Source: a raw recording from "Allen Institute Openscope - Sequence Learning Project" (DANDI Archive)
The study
Head-fixed mice on a running wheel passively watch three 2 s greyscale natural movie clips (A, B, C) while two-photon microscopy images four visual cortical areas at two depths each. Random-order sessions come before and after training on A-B-C. The study asks whether cortical neurons come to predict a learned sequence, and whether this is common to several areas.

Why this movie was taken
One recording of many, not chosen for its content; a random-order session with no earlier training on record. Awake male mouse 684475, 101 days old, Cux2-CreERT2;Camk2a-tTA;Ai93: GCaMP6f in upper-layer excitatory neurons, brighter when a cell fires. Anteromedial visual cortex (AM), 275 µm deep, 69 min into the session. Left: fluorescence; right: same field as dF/F against each pixel's median in this clip (0 to +51%). 142 frames, about 0.42 s apart, 4 raw frames averaged each; 1.21 µm pixels; smoothed, motion-corrected. Flickering speckle is noise; brief events are blurred. Onsets (s), 2 s each: grey -1.2, 22.8, 26.8, 44.8; A 0.8, 28.8, 40.8, 42.8, 48.9, 52.9, 56.9, 58.9; B 2.8, 4.8, 6.8, 14.8, 32.8, 36.8, 38.8; C 8.8, 10.8, 12.8, 16.8, 18.8, 20.8, 24.8, 30.8, 34.8, 46.8, 50.9, 54.9. Running: 3 s means of 22-37 cm/s, except 3 at 12-15 s.

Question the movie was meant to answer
Which parts of the field, if any, change brightness, when, and is there any relation to clips, grey screen or running?

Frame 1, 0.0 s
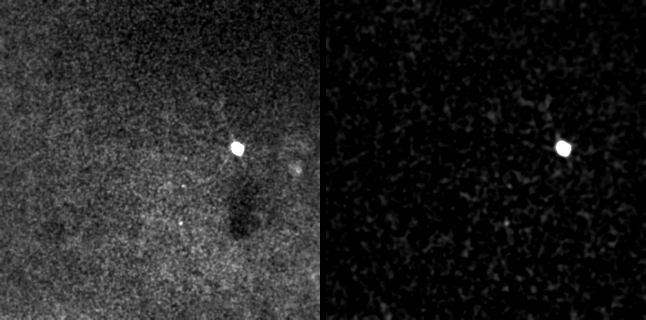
The system is a patch of upper-layer cortex in AM, a higher visual area, 275 µm down, where Cux2-lineage excitatory neurons carry GCaMP6f. When such a neuron fires, calcium enters through voltage-gated channels, binds the sensor and brightens the soma; the signal then decays over several hundred milliseconds as calcium is pumped out. Fluorescence therefore reports bursts better than single spikes. In other work, AM neurons respond to moving patterns and are also modulated by locomotion. The clips come in random order with no earlier training on record, so this serves as a baseline: do cells follow A, B or C, the grey screen, running, or none of these?

At this moment the screen is grey and the mouse is running, yet one neuron is strongly active, its compact soma saturating the dF/F scale, so it is at least about 50% above its own median. A faint process rising from it is probably a dendrite sharing the calcium signal. The activity may have begun before the movie, so grey cannot be called its cause. A few puncta, perhaps dendrites or axons in cross-section, are slightly raised. The remaining tissue is diffuse, quiet neuropil with few resolvable somata, consistent with sparse firing or weak resting fluorescence. The elongated dark patch beside the active cell is probably a blood vessel or its shadow.

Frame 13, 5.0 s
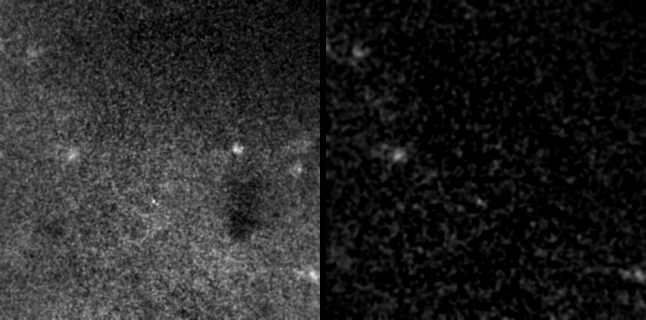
The dominant neuron stops bursting and clears its calcium. Its soma is still saturated as A begins, down to about 20% by 1.7 s, and close to its median by 2.5 s. A fall this smooth, over about two seconds, suggests extrusion and sensor unbinding after a strong burst, so A did not start the event. The soma stays visible afterwards, so its resting fluorescence is high.

Activity then moves to other cells. In A, a soma near the lower margin brightens from 1.7 s, about 0.9 s after onset, with a weaker neighbour, and one on the opposite side joins briefly; all are quiet early in B. Late in B, a small bright punctum, probably dendrite or axon in cross-section, lights up and persists weakly, and a cell cut by the field edge flashes at 4.6 s. By 5.0 s the opposite-side soma is active again, with another soma on that side and the lower-margin neighbour.

These brief, moderate rises suggest sparse firing by changing cells. The last group appears about 0.2 s after the second B starts, so either B presentation could have driven it. Running stays fast, so running speed alone does not explain the succession; single trials cannot show clip preference.

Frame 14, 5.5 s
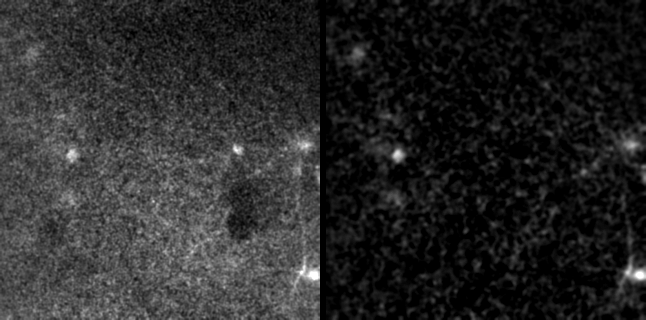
The neuron at the lower margin, only moderately active at 5.0 s, now fires a strong burst: its soma saturates the dF/F scale, and thin processes beside it brighten in the same frame. One can be followed, fading, for roughly 90 µm. Back-propagating spikes opening calcium channels along the dendrites would probably explain this, although local dendritic spikes or a neighbouring cell's dendrite are possible. This is the neighbour that rose weakly late in A; the soma about 30 µm away that led then stays almost quiet, so the two are separate cells.

Other neurons join in. The soma on the opposite side that was active at 5.0 s brightens further, a weaker one appears near it, and a cell higher along the same margin as the bursting neuron switches on with nearby puncta. The earlier upper soma stays only weakly raised.

This is the most widespread activity so far, about 0.7 s into the second B. The diffuse tissue also brightens modestly across the field, though scattered light could contribute because the vessel shadow brightens too. A visual response is plausible, but shared arousal or running input could also recruit several cells; the next B at 6.8 s offers a test.

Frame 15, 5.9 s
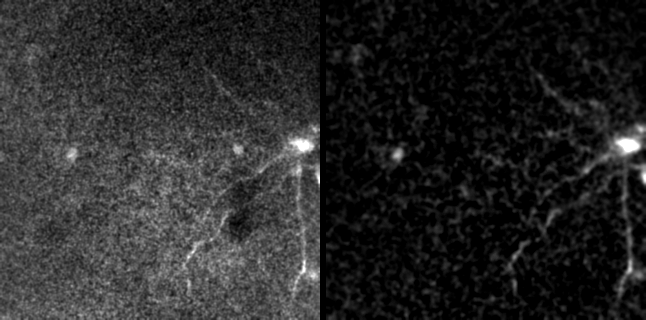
The neuron higher along the margin, only moderately raised at 5.5 s, now fires a strong burst that saturates its soma, and calcium rises through a wide dendritic arbor. The punctum beside it at 5.5 s lies on one of these branches. Two oblique processes run past the vessel, the longer reaching roughly 200 µm, and a third extends away on the other side. Spikes back-propagating and opening dendritic calcium channels would probably do this; the frame rate cannot show which lit first. A second cell cut by the margin is also saturated, so some branches may be its own.

The vertical process I linked to the lower-margin neuron now runs up toward these two cells, so it is probably their dendrite. That lower soma falls from saturation to about 20% in one frame, suggesting a brief event. The opposite-side cells also fade, the strongest of them slowly. Activity thus concentrates locally 1.1 s into B; clip, running and internal drive remain possible causes.

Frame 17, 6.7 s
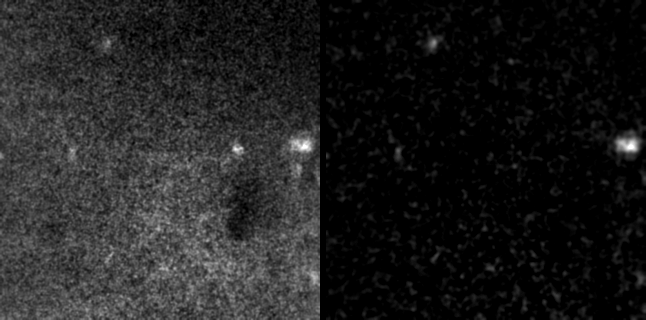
The strong burst is ending, and calcium clears from the dendrites before the soma. By 6.3 s the oblique branches have faded sharply while their soma is still saturated; by 6.7 s no branch stands out, yet that soma, though dimmer, remains the strongest signal. Thin dendrites have more membrane per volume, so pumps and exchangers probably empty them sooner. A weaker dendritic signal would also sink into noise first, and a small focal shift could hasten the loss. Some continued somatic firing is possible too.

The neighbour cut by the margin falls over the same interval, and the vertical process disappears with it, so their ownership stays unresolved. The opposite-side soma also declines to a trace, while a different soma above it switches on moderately at 6.7 s.

The local decline occurs while B is still playing, so the clip does not sustain this firing. The new cell brightens at about the end of this B, too early to credit the next presentation.

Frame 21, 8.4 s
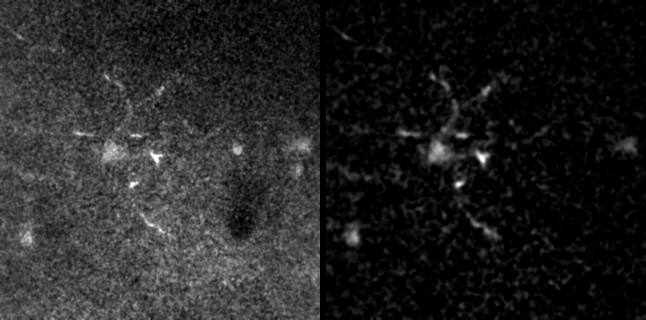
Another neuron, away from the earlier margin group, now fires, and calcium fills a wide arbor. By 8.0 s a few broken segments are faintly raised; by 8.4 s a soma stands out with branches radiating about 100 µm or more on several sides. These are probably a pyramidal cell's dendrites, their gaps marking where they leave the thin focal plane. Two compact segments outshine the soma, probably because thin dendrites reach high calcium quickly and the soma may be partly out of focus. Local dendritic spikes could contribute, and some segments may belong to another cell.

A separate soma on that side switches on at 7.1 s, about 0.3 s into the third B, peaks near 25% at 7.6 s and holds through 8.4 s. That timing makes it a candidate B response, although it was not clearly active in the two earlier Bs. The soma that lit at 6.7 s fades within a frame or two, and the saturated margin cell keeps clearing, to about 14%.

The third B did not repeat the second's margin-cell burst, which weakens a fixed response to B in that cell, though adaptation is possible. The new arbor lights before C.

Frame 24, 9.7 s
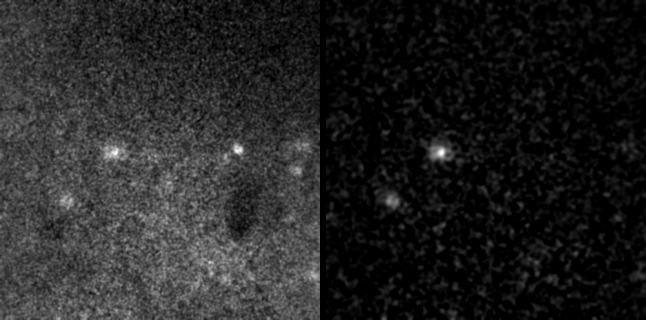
The arbor neuron's calcium signal shifts from its dendrites to its soma. At 8.8 s, as C begins, the branches are already fading while the soma brightens; by 9.2 s the soma is near the top of the scale with only traces of branches, and by 9.7 s it stands alone, slightly smaller. Fast clearance from thin dendrites would fit, as in the earlier margin cell, while slower calcium build-up or continued spiking could sustain the soma. A slight axial shift is also plausible, because the soma turns from broad and diffuse to compact and the vessel shadow changes shape.

The separate soma on that side weakens and is gone by 9.2 s. Another nearby soma appears moderately at 9.7 s, about 0.9 s into this first C, so it is a candidate visual response, and the next C at 10.8 s can test it. The arbor neuron's event began before C, so C could at most have prolonged it. Active cells remain few and changing.

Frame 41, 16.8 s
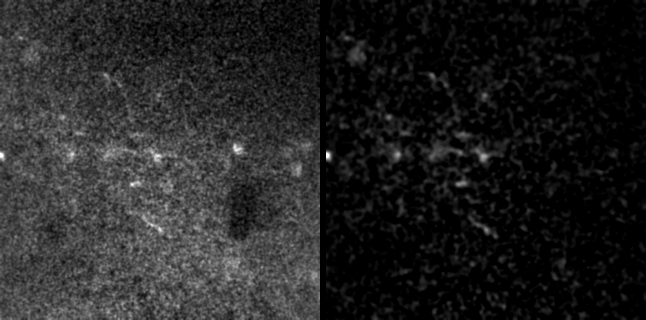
The arbor neuron fires again after several seconds of silence: dendritic segments light around its faint soma at 16.8 s, with the branches outshining it as at 8.4 s. The same segments recur at the same places, which supports one pyramidal cell with a fast dendritic calcium signal. The first event came late in a B; this frame falls at the change from B to C, so late B, the first moments of C, or internal drive are all possible. A different cell, cut by the field edge, is saturated at the same time.

In between, firing stays sparse but begins to follow C. The soma that rose 0.9 s into the first C rises again about 1.0 s into the second and 1.1 s into the third, so C is now a good candidate, although it also rises once in B, at 15.6 s. A compact neuron beside the vessel is weakly active 1.3 s into the first C and bursts to saturation 1.4 s into the second, but is silent in the third. The bright vessel-end neuron shows a moderate rise, about 19%, with the first of these. Another cell below the vessel is active at 13.9-14.3 s, late in the third C.

Several of these cells fire while the mouse barely runs, so fast running is not required.

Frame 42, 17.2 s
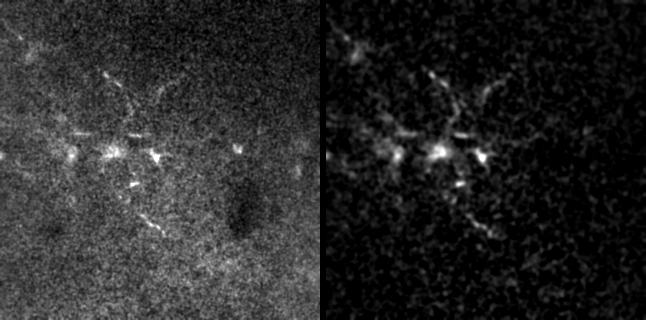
The arbor neuron's calcium keeps rising, now in the soma as well as the dendrites. In about 0.4 s its faint, diffuse soma reaches the top of the dF/F scale, the compact segments beside and below it brighten too, and one branch becomes traceable from near the soma for roughly 100 µm. In the first event the branches faded as the soma rose; here both climb, favouring continued spiking that back-propagates into the arbor. The soma's lag probably reflects slower calcium build-up in its larger volume; in layer 5 neurons of V1, somatic calcium signals also rise and decay more slowly than dendritic ones (PMC6974354).

A compact spot on the other side brightens with a hazy surround. It lies exactly where a soma fired by itself at 5.0-5.9 s, while this arbor was silent, so it is probably a separate neuron, although a branch passing over it could add signal. The edge cell fades from saturation to about half, so cells are not all rising together, even though the diffuse tissue brightens modestly across the field.

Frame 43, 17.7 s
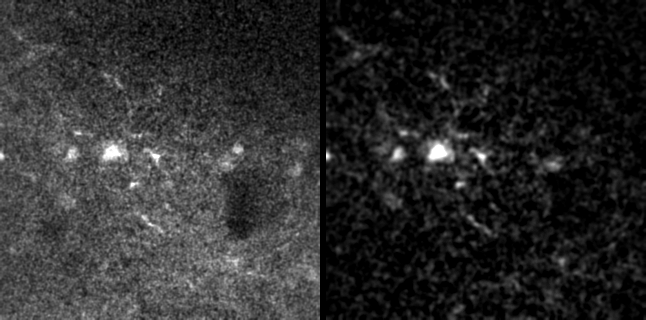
The arbor neuron's calcium signal begins to shift from dendrites to soma, repeating the order of its first event. The soma goes from a broad haze to a compact, saturated, roughly triangular body, as expected of a pyramidal cell, while the compact segments and branches dim only by about 10-25% and break into pieces. Calcium clearing first from thin dendrites while the soma still accumulates it, perhaps with a few more spikes, would explain this. The spot on the other side stays as bright as before and turns more compact.

Two cells that favoured earlier Cs also rise, about 0.9 s into this one: the soma between the arbor and the far side of the field, at about 14%, and, more weakly, the compact neuron at the end of the vessel. A cell below the vessel is raised with them. Such repeats at a similar delay support a response to C. The edge cell brightens again.

The diffuse tissue is near its brightest of the clip so far, vessel shadow included, so part of this may be shared input and part scattered light. Both arbor events span a B-to-C change, so the next one, at 34.8 s, will test whether that is coincidence.

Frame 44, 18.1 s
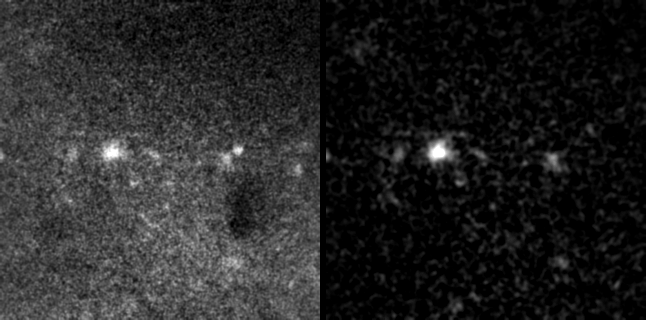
The arbor neuron's calcium signal is now confined almost entirely to its soma, completing the dendrite-to-soma sequence of the first event. Over about 0.4 s the compact segments beside and below the soma roughly halve and the oblique branch below them breaks up, while the soma stays saturated, though with a smaller core. Faster clearance from thin dendrites probably explains this, with the soma emptying slowly or receiving a few more spikes.

The spot on the opposite side of the soma dims as well, but it keeps more of its signal than the thin branches, as expected of another neuron's soma. The compact neuron at the end of the vessel strengthens to about 26%, 1.3 s into C, close to the delay of its rises in the first two Cs, so a late-C response gains support; the cell below the vessel stays moderately raised. Signal is therefore not being lost everywhere, which argues against defocus as the main cause of the branches fading. The edge cell fades again. C is still playing, so it does not sustain the arbor neuron's dendritic signal.

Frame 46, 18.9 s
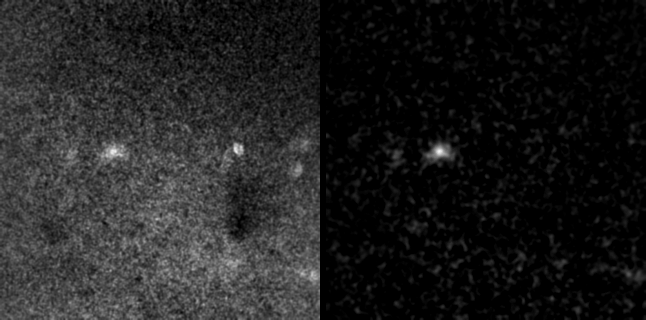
The arbor neuron is now clearing calcium from its soma, the last stage of this event. The soma is still saturated at 18.5 s, though over a smaller core, and by 18.9 s most of it is below the top of the scale with a fainter skirt where the proximal dendrites probably leave. Its drop comes well after the dendrites faded, as slow extrusion from a large volume after a strong burst would predict; a few later spikes may have prolonged it. Much of the decline precedes the next C, which starts only at about 18.8 s, so that clip did not cause it.

The moderately active cells around the vessel also decline, the upper one to a trace by 18.5 s and the lower by 18.9 s. Both rose in mid-to-late C and end with it. The weak spot beside the arbor soma outlasts the branches, in keeping with a separate cell. At 18.9 s the lower-margin neuron that burst at 5.5 s begins to brighten again, almost at the onset of the next C and probably too early for that clip to have driven it.

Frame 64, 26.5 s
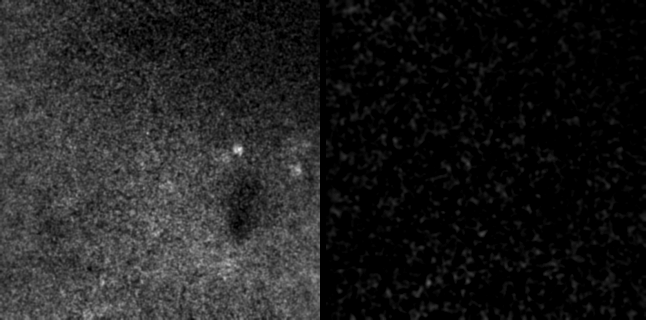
Two or three neurons fire repeatedly in C while the arbor neuron slowly clears. Its soma is weak by 20.2 s, a trace at 21.9 s and near its median by 24.0 s. This tail is long for GCaMP6f, so a few late spikes or slow extrusion after a heavy burst probably prolong it.

The lower-margin neuron bursts again at 19.3-19.8 s, to about 37%, spanning the change from C to C. Meanwhile the compact neuron at the end of the vessel fires 1.4 s into one C (20.2 s), saturates about 1.5 s into the next (22.3 s), and rises to about 23% at 26.1 s, 1.3 s into the last. It has now risen in six of seven Cs at nearly the same delay, so a response to a late part of C is likely. The C-preferring soma near the arbor precedes it each time, peaking 0.8-1.1 s after onset (19.8, 21.9, 25.6 s), and has risen in all seven Cs. These two cells probably follow different moments of the same clip.

Both decay in grey, and the noted cells are nearly silent from 24.0 to 25.2 s, during fast running, so running alone does not drive them.

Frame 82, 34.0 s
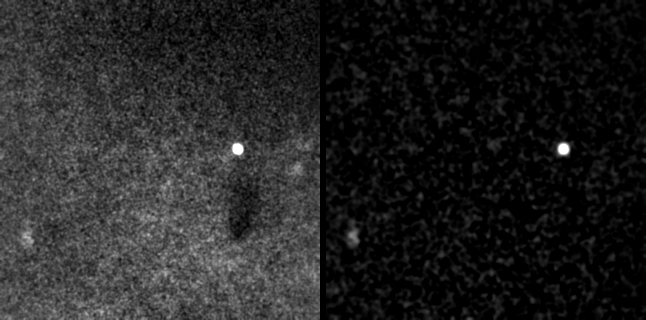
The neuron at the end of the vessel fires its first saturating burst since the opening seconds. It is at baseline at 31.5 s and saturated by 31.9 s, about 1.1 s into C, and by 32.4 s several processes radiate from it, probably dendrites carrying calcium from back-propagating spikes. By 33.2 s the processes are gone, and the saturated core is smaller at 34.0 s, again with dendrites clearing before soma. The lobe beside it lies where its compact neighbour fired alone, so both cells are probably active. The burst began well before B, so B did not cause it; C may have, although most earlier Cs produced no burst here.

The C-preferring soma near the arbor also rises, from 31.5 s, and another soma joins it briefly. Beforehand, grey is not wholly quiet: the vessel neighbour flickers at 27.3 s and a soma near the field edge at 28.2 s. In A, the soma near the lower margin that rose in the first A brightens again, 0.6 s after onset, fades late in the clip, and reappears at 31.5 s in C.

In B, the distant soma that fired in the third B switches on about 0.4 s after onset and peaks at 33.6 s, which strengthens a B response.

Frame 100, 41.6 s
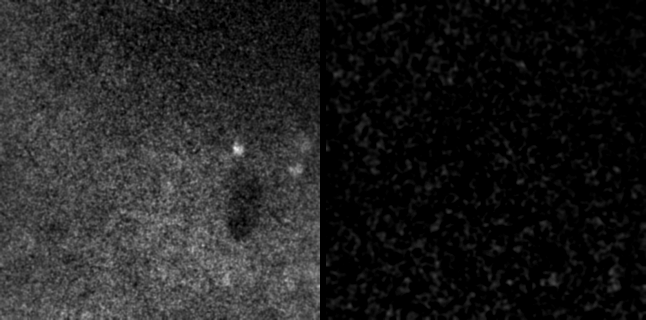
The neuron at the end of the vessel clears most of its second burst by 35.3 s, then rises again to about 35% at 36.1 s, 1.3 s into C, before fading to a trace by 37.4 s. Its compact neighbour rises to about 40% in the same frame, and the C-preferring soma near the arbor peaks slightly earlier, at 35.7 s. Three cells thus share this C, each at the delay of its earlier C responses.

The arbor neuron's B-to-C test fails. Neither branches nor soma rise between 34.5 and 37.0 s, so the previous pairing was probably coincidence or is unreliable.

Far from the vessel, the soma that was active at 33.6 s is silent during C and fires in both following Bs, peaking 0.6-0.7 s after each onset (37.4 and 39.5 s) and nearly clearing between them. It has now responded in four of seven Bs and in no other clip, a candidate B preference with frequent failures.

At the end of the second B another neuron, below the vessel, bursts to saturation at 40.8 s with short processes, then clears within a second. Its rise starts at 40.3 s, before A, so A did not start it. Running stays fast throughout, so speed alone does not explain the switching.

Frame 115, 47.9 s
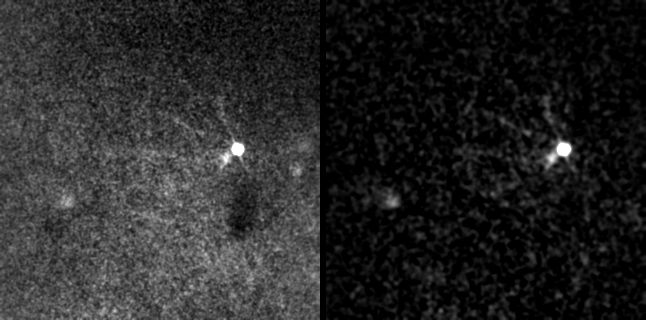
The vessel-end neuron fires a third strong burst. It is at baseline 0.7 s into C, yet by 47.9 s its soma saturates and thin processes, probably dendrites invaded by back-propagating spikes, extend roughly 70-100 µm. This is about 1.1 s into C, the same delay as its rises at 31.9 and 36.1 s, so C may help drive it, although most earlier Cs left it quiet. The lobe beside it again matches the position of its neighbour, a frequent late-C responder. The C-preferring soma near the arbor is active too, from 47.5 s.

Earlier, late in the second A, the arbor neuron fires weakly: the same compact segments light at 44.6 s, about 1.8 s into A, and its soma peaks one frame later and fades through grey. No B-to-C change precedes this event, so that pairing is not needed. A hazy soma roughly 80 µm from it brightens in the same frames and is a separate cell. The lower-margin soma that rose in the first two full As rises again in both of these, weakly, which strengthens an A preference. Grey starts no new burst, and fast running accompanies both quiet and firing.

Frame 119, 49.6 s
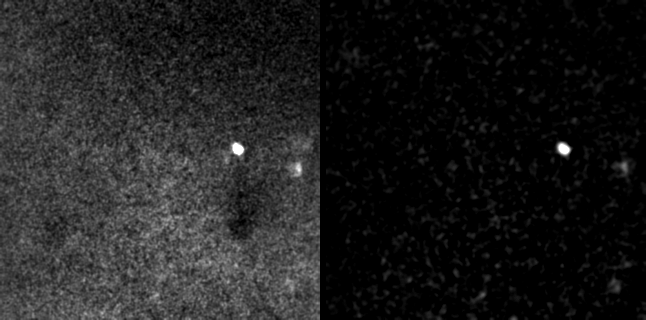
The vessel-end neuron reaches the peak of its third burst, then loses calcium from its dendrites while its soma stays full. At 48.3 s at least three fine branches radiate from the saturated soma, the longest roughly 120 µm, probably invaded by back-propagating spikes; a faint process beyond the vessel may be its own or another cell's. By 48.8 s the branches are gone, and through 49.6 s only the saturated core remains, shrinking slowly. Faster clearance from thin processes fits; the vessel shadow looks broader in the same frame, so a small focal shift could sharpen the loss.

The lobe beside the soma fades faster than the soma. It sits exactly where the neighbour fires alone, so it is probably that cell ending its own late-C response, perhaps with a proximal dendrite on top. Another soma, near the field edge, brightens strongly at 48.3 s and falls by more than half by 49.2 s, while the C-preferring soma falls silent. These rises, and the loss of dendritic signal, precede A, so mid-to-late C or internal drive remain the candidates. At 49.6 s, 0.7 s into A, the lower-margin soma that favours A rises weakly again.

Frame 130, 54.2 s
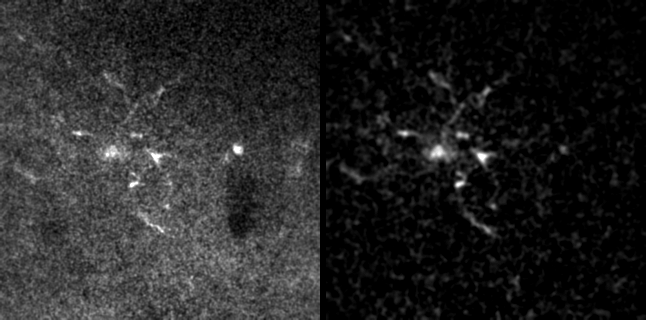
The arbor neuron fires again, its first strong event since 16.8 s: at 54.2 s calcium fills branches on several sides around a hazy soma, with some compact segments outshining it. Two segments are already raised at 53.8 s, while the soma is still near baseline, so the dendritic signal leads by about a frame. This comes about 0.9-1.3 s into A, before the next C, so neither B nor a B-to-C change is needed. With the weak event late in an earlier A, a late-A response is conceivable, but internal drive fits as well.

The vessel-end neuron, partly cleared at 51.3 s, rises again from 51.7 s and saturates by 52.1 s, about 1.2 s into C, close to its earlier delay. Every in-clip rise seen in this neuron has now come in C, though many Cs failed. Its neighbour fires at 52.1 s and more strongly at 53.0 s, just after C ends, and rivals the fading soma at 53.4 s, so it is a separate cell. The C-preferring soma near the arbor rises at 51.7 s as usual.

Far from the vessel, a hazy cell is active late in A. Another soma, active from 50.0 s, bursts to near saturation at 51.7 s and fades by 53.4 s. The lower-margin soma rises weakly again 0.9 s into A.

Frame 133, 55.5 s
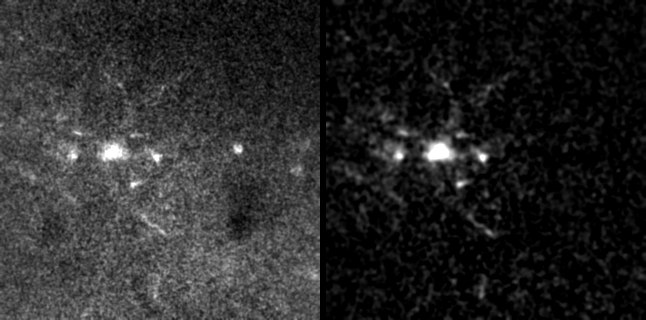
The arbor neuron's soma fills while its dendrites stay loaded. Its soma goes from hazy at 54.2 s to saturated at 54.6 s and stays so to 55.5 s, gaining a skirt and a stub that are probably proximal dendrites. The branches change unevenly: the distal piece weakens by 54.6 s and the two upper branches brighten and fade at different times, but the compact segments and the lower oblique branch hold near their peak until about 55.1 s. Dendrites that stay high for more than a second, rather than fading at once as in the first event, suggest continued spiking that keeps refilling the arbor.

The spot on the soma's other side climbs steadily from 54.6 s, before C begins, to its peak at 55.5 s, while the main segments are still bright. It lags the arbor, and it marks the place of a soma that fired without the arbor at 5.0 s, so it is probably a separate neuron, perhaps sharing input. The arbor soma saturates before C begins, so C did not start this burst. The vessel-end neuron stays near baseline 0.6 s into C.

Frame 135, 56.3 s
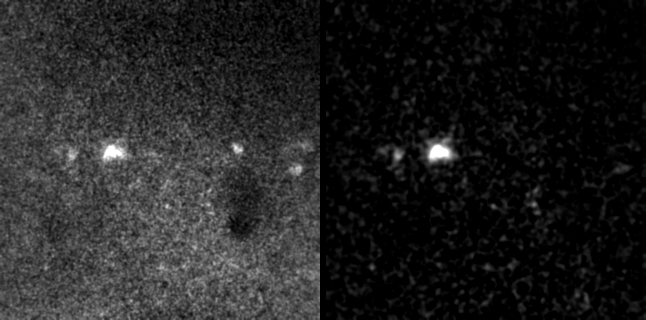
The arbor neuron completes its dendrite-to-soma sequence, with calcium now confined to a compact, still saturated soma. By 55.9 s the oblique branch and the upper branches are nearly gone; by 56.3 s the segments beside and below the soma have almost vanished too. Pumps and exchangers probably empty the thin dendrites first, while the soma clears slowly or receives a few late spikes. As it fades, the segment on the vessel side resolves into a short forked process, supporting a dendritic branch point rather than another soma.

The spot on the soma's other side dims but outlasts the branches, as in the second event, in keeping with a separate cell. The C-preferring soma near the arbor rises weakly at 55.9 s, 1.0 s into C, as it has in every earlier C. The vessel-end neuron and its neighbour remain near baseline 1.4 s into C, past the point where both had fired in the preceding C, so C does not drive either of them reliably.

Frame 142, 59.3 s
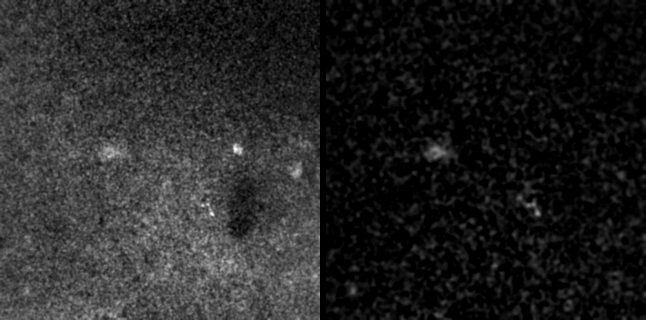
The arbor neuron clears this last burst from the soma, and no new volley interrupts it. Its saturated core shrinks from 56.3 to 57.2 s, then the whole soma fades gradually to a weak glow, just under 20%, by 59.3 s. As after the second event, this tail is long for GCaMP6f; slow extrusion after a heavy load, perhaps with a few late spikes, would explain it. The burst began about 1.3 s into an A, but the branches stay dark at the same point in this A, weakening a fixed late-A response, although adaptation is possible.

The lower-margin soma, beyond the vessel, rises by 57.6 s, is strongly active at 58.0 s, about 1.1 s into A, and is gone by 58.8 s. It is the same cell that brightened in the first A: it has now risen, sometimes weakly, in all seven complete As, usually 0.6-1.8 s after onset. Occasional rises in other clips mean the preference is not absolute, but chance is an unlikely explanation.

At 59.3 s, early in the next A, a short beaded process beside the vessel brightens without an obvious soma, probably a dendrite or axon.

